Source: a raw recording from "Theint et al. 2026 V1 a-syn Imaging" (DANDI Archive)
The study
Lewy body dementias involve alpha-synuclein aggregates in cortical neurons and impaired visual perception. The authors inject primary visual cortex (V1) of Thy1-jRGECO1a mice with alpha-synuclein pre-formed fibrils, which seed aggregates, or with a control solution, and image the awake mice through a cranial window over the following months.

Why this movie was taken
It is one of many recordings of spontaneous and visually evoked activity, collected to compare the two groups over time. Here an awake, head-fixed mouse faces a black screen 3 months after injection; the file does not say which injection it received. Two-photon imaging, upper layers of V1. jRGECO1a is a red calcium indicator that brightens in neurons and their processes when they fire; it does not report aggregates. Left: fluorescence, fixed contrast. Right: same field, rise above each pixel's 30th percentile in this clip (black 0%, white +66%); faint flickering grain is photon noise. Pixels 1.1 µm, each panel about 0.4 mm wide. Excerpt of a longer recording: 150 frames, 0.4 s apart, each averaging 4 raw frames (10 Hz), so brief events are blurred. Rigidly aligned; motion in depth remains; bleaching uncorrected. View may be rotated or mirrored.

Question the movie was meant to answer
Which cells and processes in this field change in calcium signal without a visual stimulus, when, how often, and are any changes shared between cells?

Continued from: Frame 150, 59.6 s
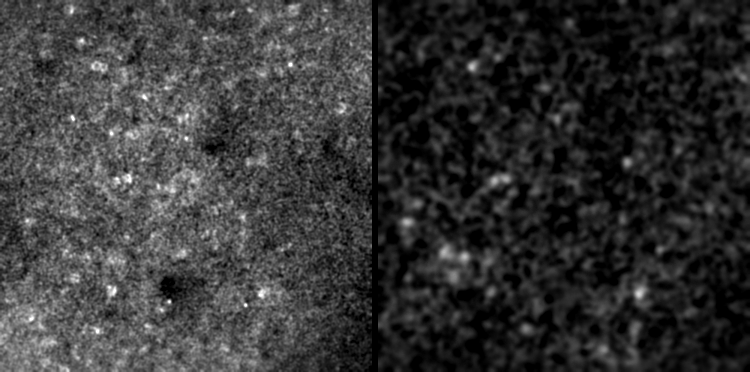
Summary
Neurons in upper V1 admit calcium when they spike, and jRGECO1a reports it until the calcium is cleared. The neuropil pools this signal from many dendrites and axons. Over the minute, selective firing by scattered cells was superimposed on about twenty field-wide calcium rises of roughly 5–13%, typically 2–3 s apart, for example near 3.2, 7.6, 12.0, 21.6, 34.8 and 56.0 s, with quiet spells between (24.0, 45.2 s). Several ended in one 0.4 s step (3.6, 12.4, 35.2, 57.2 s), as expected of an indicator that halves in 0.1–0.2 s in Thy1 mice (PMC6181368). Resting somata kept their places and contrast between high and low frames, and the tiny bright points did not brighten with the neuropil, so depth movement or laser drift explains little of this. The exception is 56.0 s, when the tissue probably moved as some 16 cells flared together. Recurrent input or arousal could drive the rises, but no behaviour was recorded. The clip ends as another builds.

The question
The movie answers this partly. Dozens of soma-sized spots, a few process-like structures and the neuropil changed without a stimulus. Most individual events lasted about 0.4–1.2 s, and many cells fired again: one about 105 µm beyond the largest gap at 8.0 s, in bouts from 11.2 to 22.0 s, and probably at 59.6 s; one about 50 µm from the gap at 12.0, 15.2, 18.0–18.4 and 26.4–27.2 s; a far soma at 5.6, 8.0, 12.0, 46.8, 53.2 and 54.8 s. Changes were partly shared: more spots were active when neuropil was high (correlation about 0.7), yet some cells fired against quiet neuropil (20.4–20.8, 35.6, 41.6 s). Spike timing and true rates remain unresolved at 0.4 s per frame. One recording of unknown injection shows no fibril effect.

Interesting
First, cells differ in how they follow the network. The neuron beyond the gap kept firing at 15.6–16.0 and 20.4–20.8 s with neuropil low, while its neighbour 50 µm from the gap fired mainly with the rises. I am fairly confident of both. Longer recordings with each cell's correlation to neuropil could test whether this is stable.

Second, the largest joint burst, at 56.0 s, coincided with probable tissue movement, so a body movement with arousal may have caused both; confidence is moderate. Pupil and running records, with a calcium-insensitive structural label, would separate firing from refocusing. The same records would test why the near half stayed active longer at 47.2 s and led at 50.4–50.8 s.

Third, several tiny points, including one beside the largest gap, persist from 0.0 to 59.6 s without clear calcium transients. In other work jRGECO1a accumulates in lysosomes as bright, poorly responsive puncta (PMC4846379), and lysosomal autofluorescence also occurs in mouse cortex (PMC10067636), so they may be either. Their persistence is clear, their identity a guess; they cannot be called alpha-synuclein aggregates. Spectral imaging, then LAMP1 and phospho-synuclein staining of the same tissue, would test this.

